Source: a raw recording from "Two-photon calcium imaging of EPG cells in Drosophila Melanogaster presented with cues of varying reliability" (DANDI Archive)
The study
The authors image EPG (head-direction) neurons in head-fixed Drosophila walking on an air-supported ball, with visual and wind cues of varying reliability, to ask how cue reliability shapes the head-direction signal and how cues are combined and learned.

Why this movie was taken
One of many recordings across flies and cue conditions. Here a bright stripe and wind are presented together, both in closed loop (moving with the fly's turns), throughout. Adult female, fly 31, 60D05/GCaMP7f; brighter means higher calcium. The protocerebral bridge runs across the frame; each half maps the full circle of directions. Top: fluorescence, mean of 12 planes, so depth is lost. Bottom: rise above each pixel's 20th percentile in this clip, more smoothed; steady signal is removed and residual brain movement can appear. 183 frames, 0 to 59.48 s, about 0.33 s apart (3 volumes averaged); excerpt from a longer recording, the most turning of three random stretches. Rigid motion correction, fixed contrast, no bleaching correction; rotated 90 degrees, possibly mirrored; scale not recorded. Heading, cumulative degrees, every 1.5 s from 0 s: 0 -72 -85 -35 -99 -36 -92 -70 -21 -96 23 4 -89 -115 -161 -119 -68 5 -13 -20 -15 -4 -17 -96 -176 -188 -160 -130 -67 -26 -104 -90 -125 -123 -123 -116 -136 -114 -88 -63.

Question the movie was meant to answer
How is EPG activity distributed along the bridge over time, and how, if at all, does it relate to the fly's turning?

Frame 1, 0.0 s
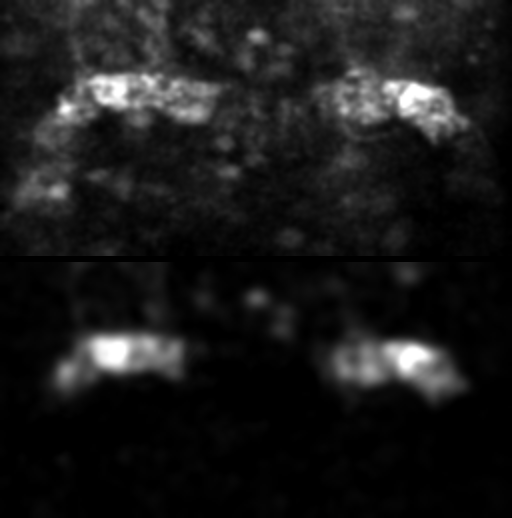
EPG neurons form the fly's compass. Their dendrites tile the ellipsoid body ring, and their axons project to glomeruli of the protocerebral bridge, so one focus of activity on the ring appears as two, one in each half of the bridge. From other work, local excitation and broad inhibition, the latter partly through Delta7 neurons in the bridge, hold this "bump" together. PEN neurons push it around when the fly turns, and inhibitory ring neurons carrying visual and wind signals tie it to the outside world through plastic synapses. With stripe and wind both following the fly's turns, the recording tests whether the bump tracks heading when two cues are available.

At heading zero, an arbitrary reference, the compass already holds a heading estimate: GCaMP7f reports one dominant calcium peak in each half, both in its outer-middle portion, and both persist once steady signal is removed. This pairing is what a single ring bump should produce. Weaker activity extends toward the midline in both halves, and a small lateral focus sits beside the peak in one, so the bump is broad or uneven. Parts of the bridge's inner and far lateral regions show little rise, consistent with inhibition there. One frame cannot show whether the bump follows turning.

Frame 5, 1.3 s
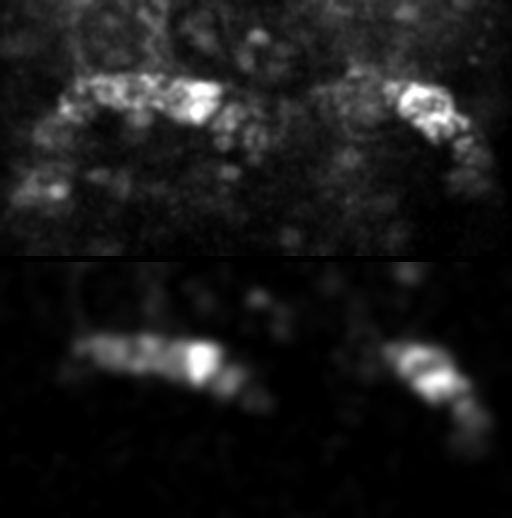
The compass has updated its heading estimate, apparently as the fly turned: heading is -72 degrees by 1.5 s. The EPG bump stays near its starting place until 0.7 s, then shifts within about 0.7 s. In one half the outer-middle peak dims while glomeruli nearer the midline light up; in the other, activity leaves the inner glomeruli and spreads laterally. Moving the same way along the whole bridge, toward the midline in one half and away in the other, is what one bump rotating around the ring should produce, and brain movement would not dim old glomeruli while new ones brighten.

The halves do not shift equally: one peak seems to jump past intermediate glomeruli, while the other moves less. Lingering calcium and a broad bump may explain this. PEN neurons probably push the bump while the moving stripe and wind pull it through ring neurons; one turn cannot separate these inputs, and heading is too sparsely sampled to time the lag.

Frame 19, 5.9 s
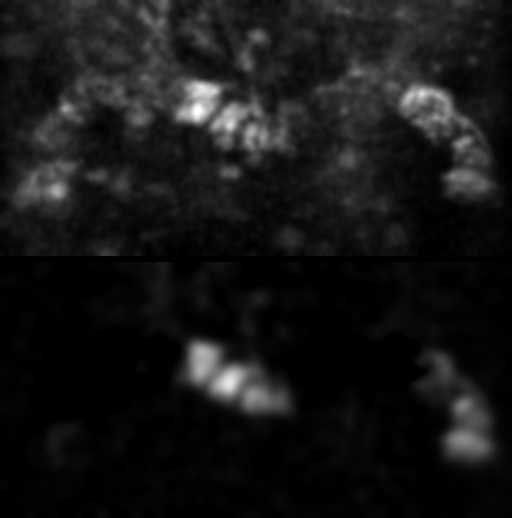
The compass follows the fly's turn back and forth, which strengthens the case for heading tracking. In the half where activity had moved inward, EPG calcium shifts further toward the midline by 2.3 s as heading goes from -72 to -85 degrees. It falls back laterally around 4.2 s as heading returns to -35, then moves inward again, farthest at 5.9 s, near -99. The other half mirrors this: its lateral glomeruli brighten, dim and brighten again, as expected of one ring bump rotating both ways.

One inner-middle glomerulus is brightest for most of this time while its flanks trade activity; at both inward extremes, 2.3 and 5.9 s, its inner neighbour overtakes it. A broad bump could shift this way. A brief far-lateral focus at 2.9 s may be the bump's other edge, since a half's two ends represent neighbouring directions.

Both peaks are weaker at 2.3 and 5.9 s, possibly because glomeruli are still switching or drive has fallen. PEN input and the moving cues remain inseparable here.

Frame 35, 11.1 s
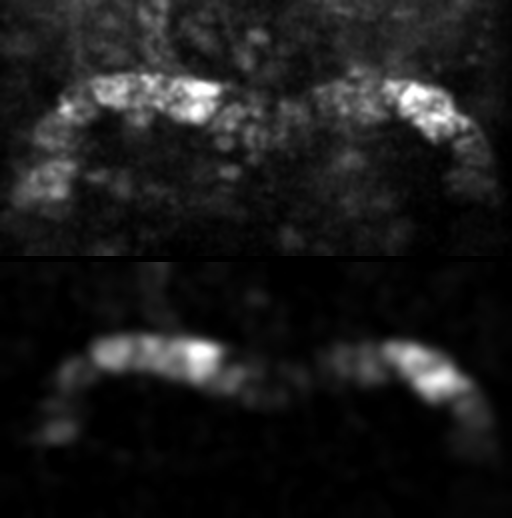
The EPG compass makes two more return trips as the fly swings back and forth, so the bump keeps a repeatable relation to heading. By 7.5 s (heading -36 degrees), calcium has shifted laterally in one half and toward the midline in the other. It reverses by 9.5 s, after heading passes -92, and continues to its farthest point at 10.1 s. By 11.1 s it has swung back, as heading moves from -70 at 10.5 s toward -21 at 12 s.

At 10.1 s one half lights both its inner glomeruli and a far-lateral focus, supporting the earlier wraparound reading. Both main peaks also weaken there, as at 5.9 s, perhaps because activity is split across a half's two ends, or because drive falls or glomeruli are changing over.

The return takes about 1 s and leaves activity spread across much of one half, with a residual lateral focus. Decaying calcium probably trails newly recruited glomeruli, though a truly broader bump is possible.

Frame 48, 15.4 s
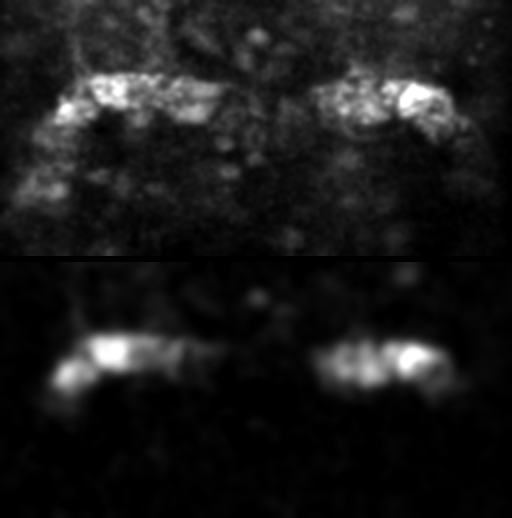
The EPG compass follows a larger swing, from heading -21 degrees at 12 s to -96 at 13.5 s and 23 at 15 s. By 12.4 s calcium has moved laterally in one half and toward the midline in the other. By 13.1 s both shifts have reversed, and at 14.1 s one half recruits glomeruli near the midline while the other lights its far-lateral end. Activity begins to retreat by 14.7 s and switches fully back by 15.4 s, into a tighter, brighter bump with little residue behind it.

The final pattern resembles that seen at heading zero, suggesting a roughly stable compass offset. The peaks dim at 14.1 s as they did near earlier extremes, so dimming may depend on bump position or on activity spreading over more glomeruli, rather than on random fluctuations in drive.

The main change takes about 0.7 s, and the peak seems to trade between separated glomeruli rather than pass visibly through those between. PEN-driven rotation, blurred by volume averaging and calcium decay, could look this way. The delay behind heading remains unresolved.

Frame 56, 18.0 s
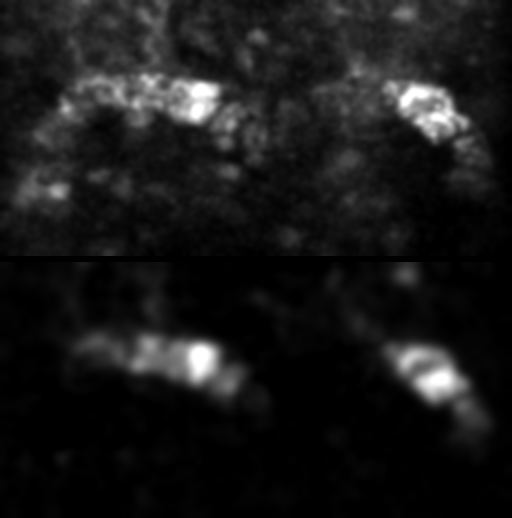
The EPG compass holds its estimate, then follows a new turn. Heading changes little, from 23 to 4 degrees, between 15 and 16.5 s, and the bump keeps its place until 16.7 s while weak activity nearer the midline fades from one half. This is consistent with recurrent excitation and inhibition stabilizing the bump, though the steady cues could also hold it.

As heading falls to -89 by 18 s, one half's lateral glomerulus dims first, at 17.0 s. By 17.6 s its main peak has collapsed into a low plateau that includes intermediate glomeruli, and by 18.0 s a peak near the midline dominates. The other half sheds its inner activity and recruits lateral glomeruli while staying bright. The coordinated shift again fits PEN-driven rotation, probably blurred by calcium decay.

Dimming here accompanies the changeover, and both peaks are strong at -89 degrees, so the earlier position-dependent explanation looks weaker, although the bump may not yet have reached those extremes.

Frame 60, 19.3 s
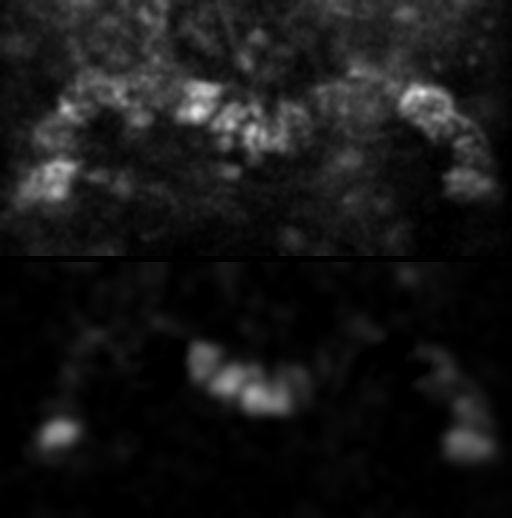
The EPG bump keeps rotating as the fly turns on, from heading -89 degrees at 18.0 s to -115 at 19.5 s, and now moves through neighbouring glomeruli in sequence rather than appearing to jump. In one half, activity is handed stepwise toward the midline. In the other, the outer-middle peak fades while the lateral end brightens, mostly by 18.6 s. This graded handover is what PEN-driven rotation should produce.

At 19.0 s a far-lateral focus begins to appear in the half whose inner glomeruli are active, and it is clear by 19.3 s. Weak activity also appears near the midline, possibly the other half's inner end. Both fit the bump wrapping around the ring.

The peaks weaken as activity spreads, so position-dependent dimming regains support, as my last caveat allowed. The bump shifts by more than the sampled 26-degree turn seems to require, perhaps because it, or its calcium signal, is still catching up with the preceding fast turn.

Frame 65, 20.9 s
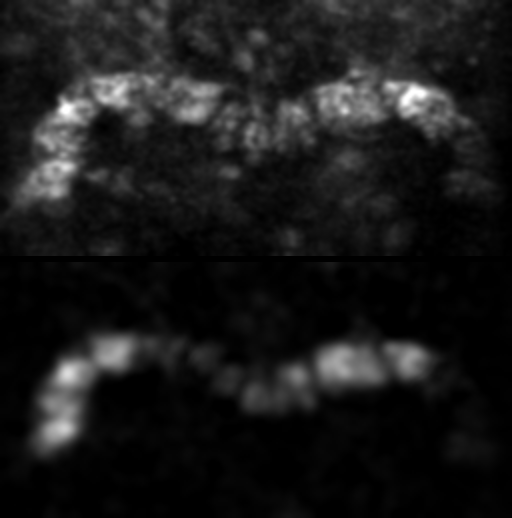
The EPG bump now rotates past the bridge's ends as the fly keeps turning, from heading -115 degrees at 19.5 s to -161 at 21 s. Until 19.9 s the split pattern largely holds: one half lights its inner glomeruli and far-lateral end, the other its lateral end and weakly its inner end. By 20.9 s the first half's inner activity has faded and activity extends inward from its far-lateral glomerulus; the other half has lost its lateral end and lights inner-middle to outer-middle glomeruli. This pairing supports wraparound over backtracking.

The changeover is not purely stepwise. At 20.3 s much of the bridge is weakly active and separated glomeruli brighten together, before the bump refocuses by 20.6 s. PEN-driven rotation blurred by calcium decay could do this, as could a cue-driven jump.

The bump seems to move farther than the sampled 46 degrees and now overlaps glomeruli active near heading zero, so my earlier "roughly stable offset" was too confident; lag, gain above one or a shifting offset could explain this.

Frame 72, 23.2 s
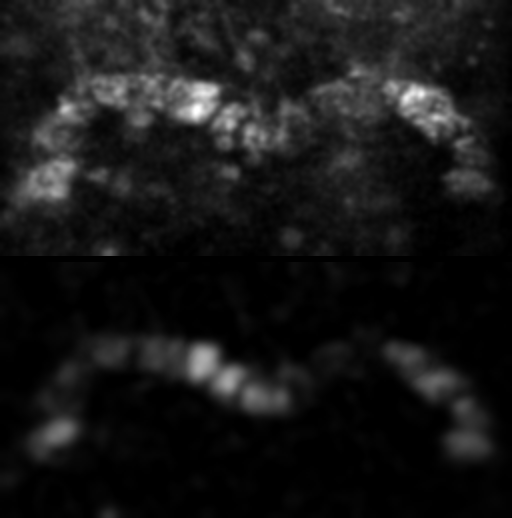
The EPG bump reverses as the fly turns back, from heading -161 degrees at 21 s to -119 at 22.5 s, and retraces its wrap around the bridge's ends. It first runs on in the old direction until 21.6 s: activity moves inward from the first half's lateral end and outward in the other, so either heading peaked after the 21 s sample or the compass lags. By 22.2 s both shifts have reversed. At 22.6 s the first half peaks far laterally and the other near the midline. Then the first half's inner glomeruli and the other's far-lateral end light up, while the old far-lateral focus lingers.

This return supports true rotation over a one-way cue-driven jump. The split pattern of about 19.3 s reappears at 22.9 to 23.2 s, weakening a lasting offset shift. At 22.6 s the bump still looks farther along than it did near -115 on the way out, consistent with lag, though gain above one remains possible. The peaks dim again with this split, favouring position-dependent dimming.

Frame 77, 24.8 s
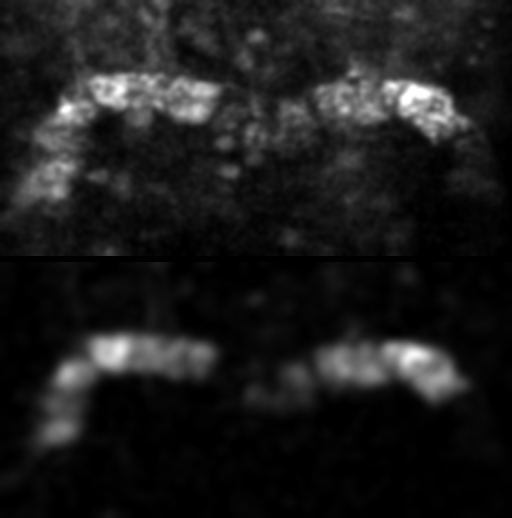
The EPG compass continues back toward its heading-zero position as the fly unwinds its turn, from -119 degrees at 22.5 s to -68 at 24 s and 5 at 25.5 s. The split, wrapped pattern largely holds until 23.9 s. By 24.2 s the first half's far-lateral and innermost glomeruli fade as an inner-middle one peaks; the other half concentrates in its outer-middle glomeruli. By 24.5 s the first half forms a plateau with bright glomeruli at both ends. By 24.8 s its outer glomeruli dominate, while the other half has lost its far-lateral end and recruited inner-middle glomeruli.

The intermediate glomeruli fill in, favouring PEN-driven rotation blurred by calcium decay over a clean cue-driven jump. The first half's far-lateral focus disappears and then returns beside the arriving bump, so its return is probably new drive at the leading edge, not residual calcium.

Brightening as the bump leaves the bridge's ends again supports position-dependent dimming. The return to near the starting pattern also argues against a large lasting offset shift.

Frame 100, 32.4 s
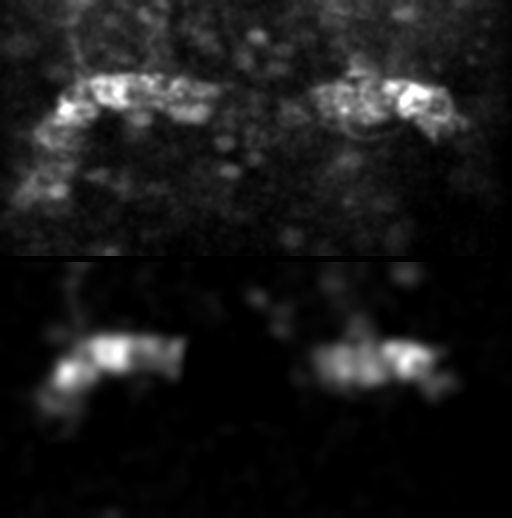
The EPG compass now holds a compact heading estimate and adjusts it while sampled heading changes only slowly. By 26.1 s, near the 5 degree sample at 25.5 s, the first half's bump has shifted laterally and the other's toward the midline, and most far-lateral and inner activity left from the big turn has gone. Both shifts reverse by 27.5 s. At 27.8 to 28.4 s, as heading drifts to -20, the first half's peak moves briefly to an inner-middle glomerulus and the other's moves laterally, about 40 degrees around the ring. This excursion is over by 29.1 s. The bump swings further back through 29.7 and 31.0 s as heading returns to -4, then partly reverses by 32.4 s.

Mostly, neighbouring glomeruli trade brightness, so the ring apparently represents changes finer than one glomerulus. The excursion exceeds the few degrees sampled, so a brief unsampled turn or drift is likely. Its peak skips an intermediate glomerulus that is near its own maximum but intrinsically dim, so uneven glomerular brightness, besides fast-turn blur, can make the bump seem to jump. Similar patterns at 26.1 and 31.0 s, both near heading zero, favour a stable offset. Recurrent connections could keep the bump compact, but the available cues may anchor it too.

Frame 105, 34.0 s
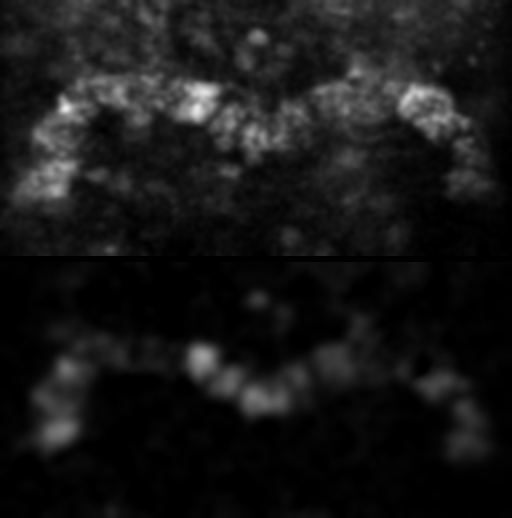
The EPG bump leaves its compact hold and rotates to the bridge's ends, but by the opposite route to the one earlier turns predict. Heading falls from -17 degrees at 33 s to -96 at 34.5 s, a change that so far moved activity inward in the first half and laterally in the other. Instead, at 33.0 s the first half's peak steps laterally and the other's steps toward the midline, both strong through 33.3 s. By 33.7 s they dim as glomeruli around the midline light up. At 34.0 s activity is split: the first half is brightest from its inner-middle to innermost glomeruli, with a far-lateral remnant, while the other keeps its inner end and begins to light its lateral end.

The bump moves about 160 degrees in 1.3 s. The glomeruli lying on the expected route stay nearly dark at 33.7 s, so it probably passed through the ends. Yet the pattern it reaches resembles that of 19.3 s, near -115 degrees, so the route is unusual and not the destination.

A fast turn the samples misrepresent, or cue input through ring neurons pulling the bump round the other way, could explain this. PEN neurons driven by the sampled turn alone should have pushed it the other way. Dimming again accompanies the split.

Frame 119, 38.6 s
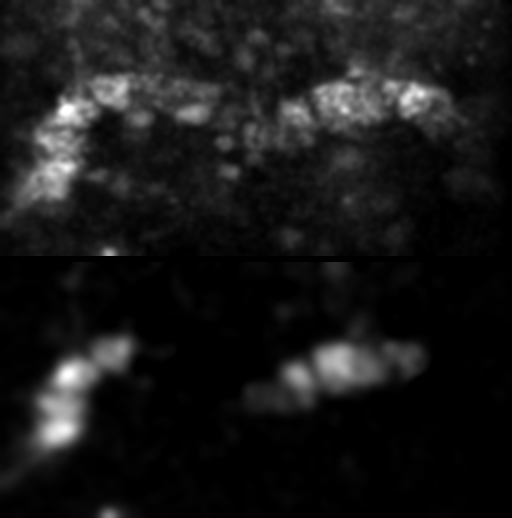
The EPG compass settles where earlier turns would place it, then follows the fly as heading keeps falling, from -96 degrees at 34.5 s to -176 at 36 s. By 34.6 s the first half's inner glomeruli and the other half's lateral end dominate, close to the pattern seen near -99 and -115 degrees. The bump then wraps in the usual direction for falling heading. By 35.6 s the first half's far-lateral end is brightest as its inner activity fades, and the other half's inner end strengthens as its lateral end fades. By 35.9 to 36.3 s a compact bump spans the first half's far-lateral to lateral glomeruli and the other half's inner ones.

The bump moves about 90 degrees for a similar sampled turn, and both halves wrap together, which fits PEN-driven rotation and not brain movement. At 36.3 s the first half's far-lateral peak is among the strongest of the recording so far, so the bridge's ends do not always dim.

The bump then holds while heading passes its -188 degree extreme at 37.5 s. By 38.6 s it has drifted slightly onward, inward in the first half and laterally in the other, although sampled heading is starting back toward -160. The shift is only about 25 degrees, so drift, cue input, calcium lag or an unsampled turn could explain it.

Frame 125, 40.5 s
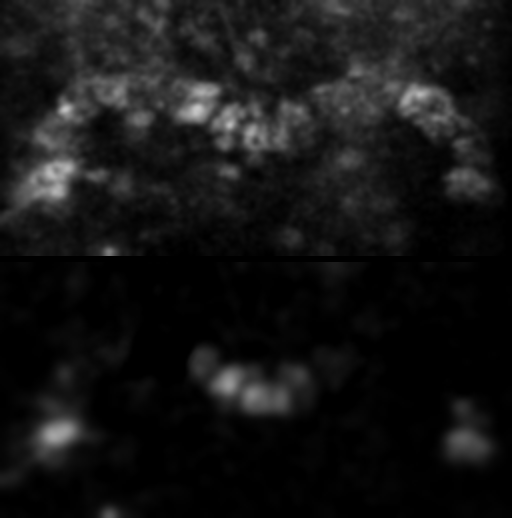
The EPG compass follows the fly back toward the bridge's ends as heading rises from -160 degrees at 39 s to -130 at 40.5 s. It holds until 39.2 s. At 39.5 s the first half's outer glomeruli fade while its far-lateral end stays bright and its inner end lights up; the other half loses its middle and outer-middle activity, keeps its inner end and begins to relight its lateral end. By 39.9 s this split dominates, and by 40.5 s the other half's lateral end has strengthened further.

Activity leaving one end of each half and reappearing at the other is the wrap seen before, now in the direction for rising heading, as PEN-driven rotation should produce. The pattern resembles that near -115 degrees at 19.3 s, so the relation to heading looks much as it did then.

The bump covers about 90 degrees, more than the 30 sampled, and mostly within 0.7 s. Lag behind the earlier part of the return, gain above one or an unsampled excursion could account for the excess, and cue input may also contribute. Dimming again accompanies this split position.

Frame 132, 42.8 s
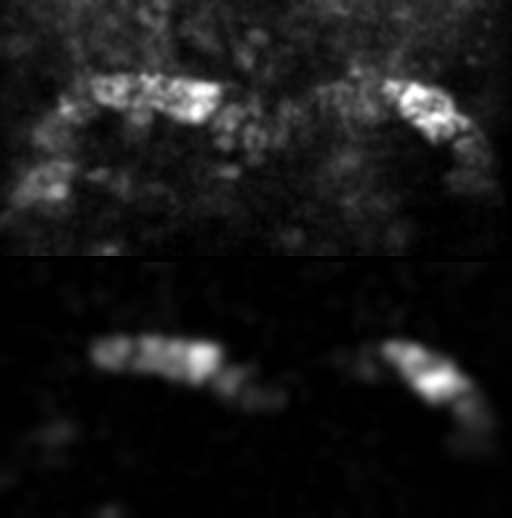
The EPG compass keeps following the fly's return turn, from heading -130 degrees at 40.5 s to -67 at 42 s and -26 at 43.5 s. The bump first broadens in both directions: at 40.9 to 41.2 s the first half's inner-middle glomerulus brightens, while activity also extends inward from its far-lateral end and outward from the other half's inner end. By 41.8 s only the side matching the turn remains strong. The first half then fills laterally into a plateau by 42.8 s, while the other hands activity from its lateral end to outer-middle glomeruli.

The brief broadening may reflect competing cue and PEN inputs, or a small unsampled turn, before inhibition suppresses one flank. The later handover fits PEN-driven rotation. The plateau resembles the one at 24.5 s, during a similar return, supporting a stable offset between the two turns. Brightening away from the bridge's ends again favours position-dependent dimming.

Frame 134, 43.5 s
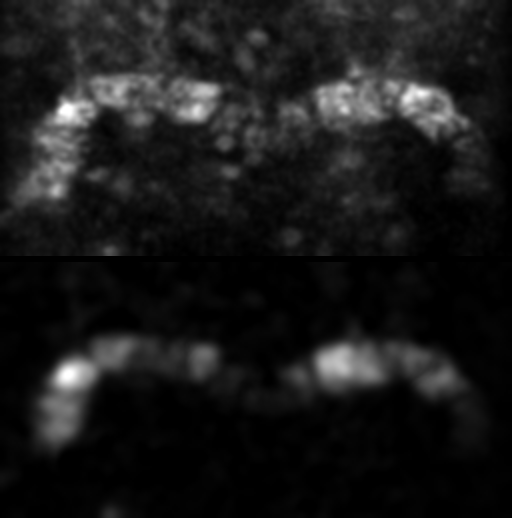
The EPG compass finishes its swing back as the fly turns from heading -67 degrees at 42 s to -26 at 43.5 s. In the first half, calcium evens out along the inner and middle glomeruli at 43.1 s while a more lateral glomerulus lights up. By 43.5 s that glomerulus dominates, and those lateral to it have joined in. The other half mirrors this, dimming its outer-middle glomeruli as inner-middle ones take over.

The newly bright glomeruli were nearly dark at 42.8 s, so they mark fresh drive at the bump's leading edge, probably from PEN neurons. The dim activity left behind in both halves is probably decaying calcium, which makes the bump look broader than its spiking.

The arrangement resembles that at 25.5 s, near 5 degrees on an earlier return, and at 33.0 s, near -17, rather than the less lateral one at 24.8 s. The bump moves about 120 degrees around the ring in 0.7 s, more than 41 sampled degrees seem to require, so the compass may be catching up with the faster turn before 42 s, or the fly may briefly have turned farther between samples; gain above one remains possible.

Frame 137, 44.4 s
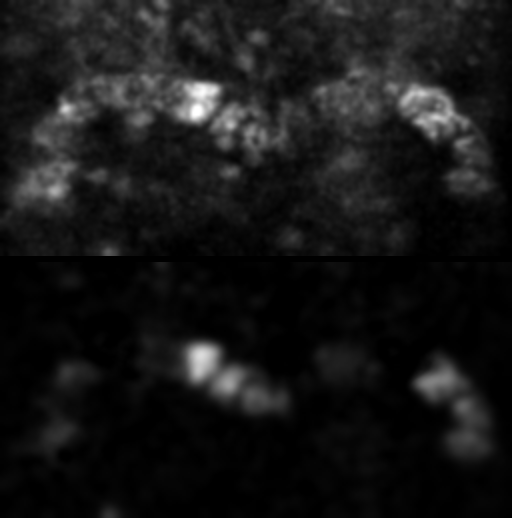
The EPG compass reverses almost as soon as its return swing ends, following a new turn from heading -26 degrees at 43.5 s to -104 at 45 s. At 43.8 s the old peaks only soften, while an inner glomerulus in the first half and the other half's outer-middle glomeruli brighten. Most of the switch comes by 44.1 s. By 44.4 s activity steps down from that inner peak toward the midline in the first half and spreads to the lateral end of the other.

Two separated peaks briefly coexist over weakly active intermediates, as near 18 s, when the fly also turned fast; PEN-driven rotation blurred by calcium decay fits both. The first half's former outer peak drops to a faint trace within about 0.6 s, limiting how long residual calcium can broaden the bump. The inner activity I called decaying at 43.5 s, at least its brightest spot, may already have been new drive, since it brightens from there. Its far-lateral activity is faint, so wrapping is at most beginning.

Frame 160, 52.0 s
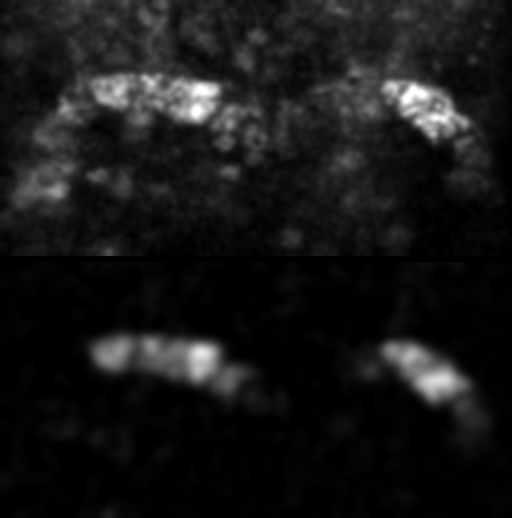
The EPG compass first follows the fly, then drifts from its sampled heading. By 45.8 s the bump has wrapped past the bridge's ends: the first half's far-lateral end is brightest and the other half's inner end is recruited. Samples of -104 degrees at 45 s and -90 at 46.5 s look too small for this, so an unsampled excursion or gain above one is likely. By 47.1 s it has returned to the split pattern, then steps slightly onward by 48.4 s as heading reaches -125.

Heading samples then stay between -125 and -116, yet the bump edges back by 49.3 s, becomes weak and broad at 50.7 s, and by 52.0 s is compact and bright over the first half's inner to outer-middle glomeruli and the other's outer-middle ones. That resembles 42.8 s, when heading lay between -67 and -26. Either the offset shifted, perhaps because a weakened bump was easily pulled by cue or PEN input, or the fly briefly turned between samples. Brightening away from the bridge's ends again fits position-dependent dimming.

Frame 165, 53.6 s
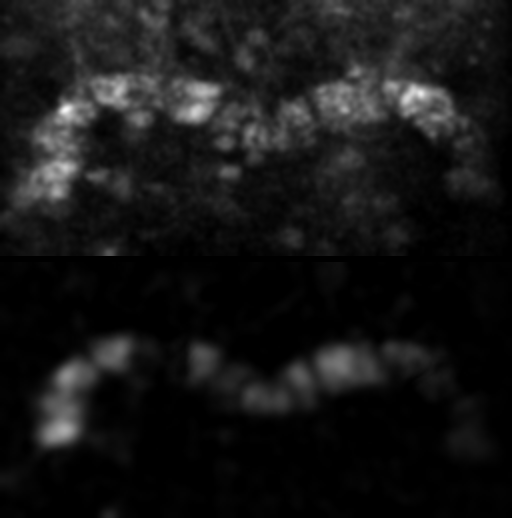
The EPG compass leaves its mismatched estimate and refocuses far around the ring, although the sampled turn is small (-116 degrees at 52.5 s to -136 at 54 s). At 52.3 s the peaks dim and activity spreads to glomeruli just lateral in the first half and just inward in the other, opposite to this turn. At 52.9 to 53.3 s most of the bridge is weakly active, but inner glomeruli of the first half and lateral ones of the other brighten in passing and then fade, the order expected if the bump rotates fast in the direction of the sampled turn. By 53.6 s the first half is strongest far laterally and the other in its inner-middle glomeruli, with a residual inner focus in the first.

This resembles the wrapped pattern near 37 s, at about -188 degrees, so the bump now lies farther round than the sample predicts and has not simply regained its offset. A fast unsampled turn out and back, conveyed by PEN neurons and blurred by volume averaging and calcium decay, could produce this. Alternatively, ring-neuron cue input recruited a competing focus while inhibition suppressed the old one. Dimming begins before the bump relocates, favouring spreading or competition over position alone.

